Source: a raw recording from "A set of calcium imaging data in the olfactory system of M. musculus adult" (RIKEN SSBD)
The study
In vivo two-photon GCaMP imaging at several levels of the adult mouse olfactory system, comparing activity during nasal airflow (natural breathing, artificial sniffing or continuous flow) and during odors at several dilutions.

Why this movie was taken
It is one of many odor trials, not chosen for what it shows. A living, tracheotomized mouse expresses the calcium indicator GCaMP3 in mitral/tufted cells of the olfactory bulb (dendrites in glomeruli, inferred). Odor: octylamine 1:100 (inferred from a file label), given for 12 s; onset about 55 s is inferred, not recorded. Artificial sniffing, one cycle per 0.6 s (inferred); no airflow trace. Both panels show the same 334 x 24 µm strip, 0.66 µm per pixel, enlarged 3x. Top: fluorescence in gray, fixed contrast, lightly smoothed. Bottom: dF/F against the mean of 48-53 s: black no change, red +30%, yellow +80%, white +150% or more, blue -25%, cyan -50%; 4 µm blur, detector offset not subtracted. 282 frames, 0.099 s apart, each the mean of 3 scans, cover 48.0-75.8 s of an 81 s recording. No motion or bleaching correction; no structures are labelled.

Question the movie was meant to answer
Does fluorescence in this strip change around the odor exposure or with the sniff cycle, and if so where and when?

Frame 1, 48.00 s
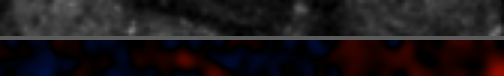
Mitral and tufted cells, the output neurons of the olfactory bulb, are being filmed in a living mouse through GCaMP3, which brightens when calcium enters during synaptic drive and spiking. Each cell normally sends one apical dendrite into a glomerulus, where its tuft receives glutamate from sensory axons sharing one odorant receptor, while periglomerular and short-axon cells regulate that input through inhibition. The finely mottled patches at either end of the strip, roughly 75-100 µm across, are probably dendritic tufts cut by the focal plane. The darker band between them would be inter-glomerular tissue or vessels, and the few compact bright spots could be somata or thick dendrites.

Because the trachea is cannulated, nasal airflow is imposed separately from breathing. Sensory neurons can respond to airflow itself as well as to odor, so the experiment asks whether octylamine adds a response on top of any sniff-locked rhythm, and in which glomeruli.

The odor is not yet due, and the tissue is near its resting calcium level. One glomerulus-like territory sits slightly above its baseline mean while the opposite one is near or just below it. That could be sniff phase, spontaneous activity, slight movement or noise; a single frame cannot decide.

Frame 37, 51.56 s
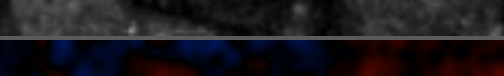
Mitral and tufted dendrites stay near resting calcium with no odor-like step, but they already pulse with the imposed sniff. The dimmer territory rises and falls as a whole by about 4% either side of its mean, once every 0.60 s. It is therefore not steadily elevated: it is above its mean at 51.56 s, and was about 4% below it half a cycle earlier.

The compact spot swings by a similar amount and the brighter glomerulus-like territory by only 1-2%, both nearly half a cycle away from the dimmer territory. Opposed phases in neighboring structures argue against a shared brightness artefact, and sideways tissue displacement at this rhythm is below 0.1 µm, though movement in depth is not measured. The same opposition appears before odor in three other trials of this field.

The likely cause is airflow drive. In rats with separately imposed nasal flow, deodorized air alone gives some mitral and tufted cells a respiration-like rhythm, attributed to mechanosensitive sensory neurons (PMC3027679). Different receptor inputs could peak at different sniff phases, or inhibition from one group could push another out of phase.

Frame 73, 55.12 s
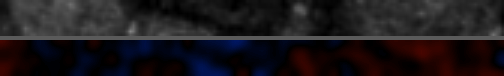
Mitral and tufted tufts are still near resting calcium, and no odor response is visible at 55.12 s. That is expected even if octylamine arrived on schedule: odor must reach the nasal epithelium, dissolve in mucus and drive the sensory neurons' cAMP cascade before their axons release glutamate, and GCaMP3 then needs more time to brighten. The exact onset is also uncertain.

The dimmer territory keeps its sniff rhythm, cresting 4-6% above its mean at 52.16, 52.75, 53.35 and 53.94 s and falling below it between crests. The crest near 54.53 s is weaker, only about 1%, within a cycle that is lower throughout, and the rhythm recovers to about 3% at 55.12 s. Airflow drive or local inhibition may therefore vary slightly from sniff to sniff. The brighter territory remains within about 3% of its mean at every phase, so a dozen sniffs of airflow have given it no strong calcium response.

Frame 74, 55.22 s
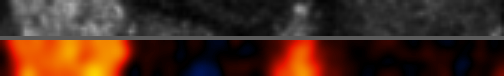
Mitral and tufted dendrites in the brighter territory now show a strong, nearly synchronous calcium rise, from about baseline to roughly 45-65% above it in one 0.1 s step. The whole patch lifts together and stops sharply at its margin, supporting the idea that it is one glomerulus whose tufts share receptor-matched glutamate input. A compact spot and the fan-shaped area beside it also rise, by about 35-40%, so the darker band is not all inactive inter-glomerular tissue; this may be the edge of another glomerulus or a stout dendrite.

The dimmer opposite territory does not join and sits near baseline. That selectivity, with structures holding position, argues against movement and against drive to all glomeruli alike. Octylamine is the likely cause given the timing, with delivery and transduction delays apparently already over. Airflow alone is an unlikely cause: this glomerulus varied by only a few percent through every phase of the preceding dozen sniffs.

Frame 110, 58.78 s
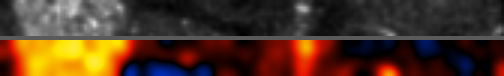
Mitral and tufted tufts in the responsive glomerulus peak only 0.3 s after the rise begins, at about 180-190% above baseline near 55.52 s, and then pulse with every sniff. Calcium swings by about 40-45 percentage points each 0.6 s while its envelope declines: successive crests fall from about 170% near 56.1 s to 121% near 58.5 s, and troughs from 137% at 55.82 s to 73% at 58.78 s. Each sniff probably delivers a fresh volley from sensory axons, and calcium falls between volleys.

The shrinking envelope probably reflects sensory-neuron adaptation, with periglomerular and short-axon cells restraining transmitter release and tuft excitation; a falling odor concentration could do the same. The compact structure pulses too, between roughly 50-60% and 90%. The fan peaks near 80% and drops to about 20% by 57 s.

The dimmer territory does the opposite at first, dipping about 8% below baseline at 55.5-55.6 s, deeper than its earlier sniff troughs. This precedes a tissue shift of about 2.5 µm starting near 55.7 s and recurs in three other trials, so inhibition driven by the active glomerulus, or reduced sensory input, is plausible. The dip beside the active glomerulus also starts before the shift but is shallower in repeats, so focus may add to it. A thin curved process brightens slowly in the dimmer territory; focus or a slow local calcium rise could explain it.

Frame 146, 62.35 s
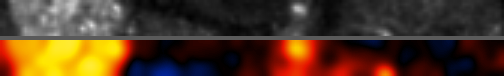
Mitral and tufted tufts in the odor-responsive glomerulus settle into a steady, sniff-locked rhythm: calcium rises to about 105-130% and falls to about 73-85% every 0.6 s, around a cycle mean near 95-105%. The slow decline seen earlier has nearly stopped. Crests below the initial peak, and falls of roughly 40 points within about 0.3 s, show that GCaMP3 is neither saturated nor too slow to follow the sniff. Sensory input renewed at each inhalation now probably balances adaptation and local inhibition.

The compact structure pulses almost in step, between about 50-60% and 80-100%, and its cycle mean climbs from about 64% near 60 s to 78% by 62 s. It returns by about 2.5 µm to its starting place over the same seconds, so movement could explain part of that gain, but not the pulsing: sideways position shows no comparable 0.6 s swing.

The dimmer territory keeps its own weak rhythm, still nearly opposite to the active glomerulus, around a mean 2-3% below baseline near 60 s and close to baseline by 62 s. The curved process stays about 20-30% up without a clear sniff rhythm, including in a repeat with little sideways movement, so a slow calcium rise is as plausible as a focal shift. Dips beside the active glomerulus persist.

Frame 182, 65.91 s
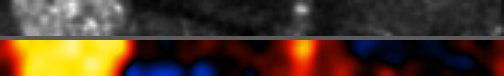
Mitral and tufted tufts in the responsive glomerulus step up modestly while octylamine is probably still present, and they keep pulsing with each sniff. Over the sniff beginning near 63.1 s, crests rise from about 105% to 121% and troughs from about 69% to 85%, lifting the cycle mean by roughly 15 points; it then stays near 100-105% through 65.91 s. Adaptation with local inhibition therefore does not steadily wear this response down. Sensory input may have strengthened over one sniff, or inhibition eased.

Tissue shifts by 1-2 µm over the same seconds, so brighter dendrites entering focus could contribute. A repeat of the same odor shows a similar step near 64 s without such a shift, so movement is not required. The compact structure keeps its rhythm without a matching gain, which fits either glomerulus-specific drive or uneven movement.

The curved process in the dimmer territory fades from about 64.1 s; loss from focus is as likely as falling calcium. The territory around it keeps its weak sniff rhythm near or just below baseline. Dips beside the active glomerulus persist near 8-10%, little changed by its step, which gives no added support for lateral inhibition.

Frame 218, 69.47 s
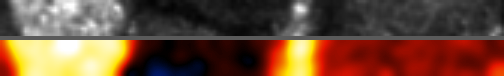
Mitral and tufted tufts in the responsive glomerulus switch from pulsed to nearly continuous activity around 67.2 s, 12 s after their response began and so probably as octylamine ends. Until 66.9 s calcium swings by about 33 points per sniff. The next crest reaches only 96%, and within a few sniffs the swing shrinks to 10-14 points. Yet calcium climbs: the cycle mean goes from about 100% to 120-125%, because the troughs fill in. The compact structure likewise loses most of its rhythm while rising from about 75% to 110-120%, and the fan reactivates.

The dimmer territory lifts at the same time, its cycle mean going from about 2% below baseline to 10-11% above by 68-69 s and its crest reaching 17% at 69.47 s. It keeps its sniff rhythm, so nasal airflow has probably not stopped. Saturation cannot explain the lost pulses, since larger swings occurred at similar brightness just after onset.

Calcium that simply tracked inhaled odor would fall now. Release from odor-driven inhibition could lift the dimmer territory, while sustained discharge of sensory neurons or excitation held within the glomerulus could drive the tonic rise. All three repeats show the same switch. Dips beside the active glomerulus shrink without disappearing, arguing against uniform brightening.

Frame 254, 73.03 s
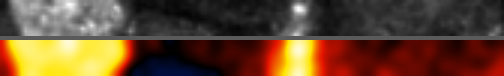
Mitral and tufted tufts in the responsive glomerulus stay strongly and almost continuously active, about 6 s past the inferred odor end by 73.03 s. The cycle mean is near 125-130% at 70-71 s and eases to about 105%, with no more than about 10 points of sniff modulation. Indicator decay cannot explain this, because the same tufts lost about 40 points within 0.3 s between odor sniffs; they are probably still being driven. Odor carried in afresh with each sniff should restore the pulses, so octylamine retained in mucus that keeps sensory neurons firing, or self-sustained excitation within the glomerulus, fits better. Tuft texture holds steady, so focus is a weak explanation for the easing.

The dimmer territory's late rise also lasts. Its cycle mean falls from about 11% to 6% but stays above baseline, while its sniff rhythm continues between roughly 1-5% and 8-11%. Moments near baseline are troughs, and 73.03 s is a crest. Persistent release from inhibition or a lasting change in airflow fits better than a brief rebound.

The compact structure stays near 125-135%, without the glomerulus's decline, so its drive may be partly separate. The neighboring dips are about half as deep as during odor.

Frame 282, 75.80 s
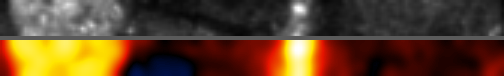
Mitral and tufted tufts in the responsive glomerulus are slowly losing calcium, from about 105% above baseline to roughly 75-95% at 75.80 s, nearly 9 s after the inferred odor end. Waning afferent drive, perhaps as retained octylamine clears, or building inhibition could explain this. The compact structure stays near 115-145%, which argues against uniform dimming and further suggests partly separate drive.

The glomerulus declines almost smoothly, with sniff modulation of only a few points, against more than 30 during odor. The dimmer territory still pulses: it falls to about 2-3% near 73.4 s, crests at 14-15% near 74.3 and 74.9 s with a dip to 7% between them, then weakens again. Those crests are one 0.6 s cycle apart and continue the rhythm present before odor, so airflow drive to this territory probably persists while its average calcium stays 6-10% above the starting level.

The strip thus ends with one glomerulus tonically active, its neighbor still following the sniff, and no full return to baseline.

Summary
Mitral and tufted cells extend dendritic tufts into glomeruli, where sensory axons sharing one receptor excite them and local interneurons restrain them. GCaMP3 reports the resulting calcium. Before odor the strip was near rest but already rhythmic: a dim territory swung about 4% either side of its mean every 0.6 s, nearly opposite in phase to a compact spot and, more weakly, to a brighter glomerulus-like territory. At 55.22 s that brighter glomerulus rose almost synchronously, peaked at about 180-190% near 55.52 s, and then pulsed by 30-45 points with every sniff around a mean that settled near 90-105%. That pattern probably reflects inhaled odor balanced against adaptation and inhibition. The dim territory dipped about 8% just after onset. Near 67.2 s, 12 s after the response began, the glomerulus's pulses collapsed while its calcium climbed to 125-130%; it then eased to 75-95% by 75.80 s. The compact structure followed but finished near its highest level. The dim territory rose to about 10% on average and kept its own rhythm. Small tissue shifts at 56-60 and 63-66.5 s blur some finer changes.

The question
Yes, in both respects. Fluorescence changes around the odor: 55.12 and 55.22 s bracket the onset in one glomerulus and the compact structure, and 62.35, 69.47 and 75.80 s show it persisting. It also changes with the sniff cycle. Before odor the rhythm is weak and clearest in the dim territory; during odor it is strong in the responsive glomerulus and compact structure; after about 67.2 s it nearly disappears there but continues in the dim territory. Three other trials of this field show the same sequence, and sideways movement does not follow the rhythm. Octylamine is the likely cause of the large response, but odor identity, onset and sniff timing are inferred, and there is no blank or airflow trace. The return to baseline lies beyond the movie.

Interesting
1. The responsive glomerulus switches from sniff-locked pulses to tonic activity as odor should end, and stays active nearly 9 s longer. GCaMP3 falls too quickly between odor sniffs for decay to explain it, and freshly inhaled residue should still pulse. Octylamine retained in mucus or self-sustained tuft excitation could. The switch is clear and recurs in three repeats; the cause is not. A photoionization detector with imaging of sensory-axon calcium or glutamate release would separate these.

2. Neighboring territories follow the sniff at nearly opposite phases, even before odor. Different airflow-sensitive receptor inputs, or inhibition between groups, could set the phase. I am confident of the opposition, seen in four trials, but not of its source. An airflow trace, deodorized air at several flow rates, brief flow arrest and local GABA-receptor block would test this.

3. The dim territory dips just after odor onset and rises when the odor should end, possibly inhibition followed by release. Confidence is moderate: both recur in repeats and the dip precedes the tissue shift, but altered sensory input could do the same. Varied odor durations, sensory-axon imaging and local GABA-receptor block would distinguish these.

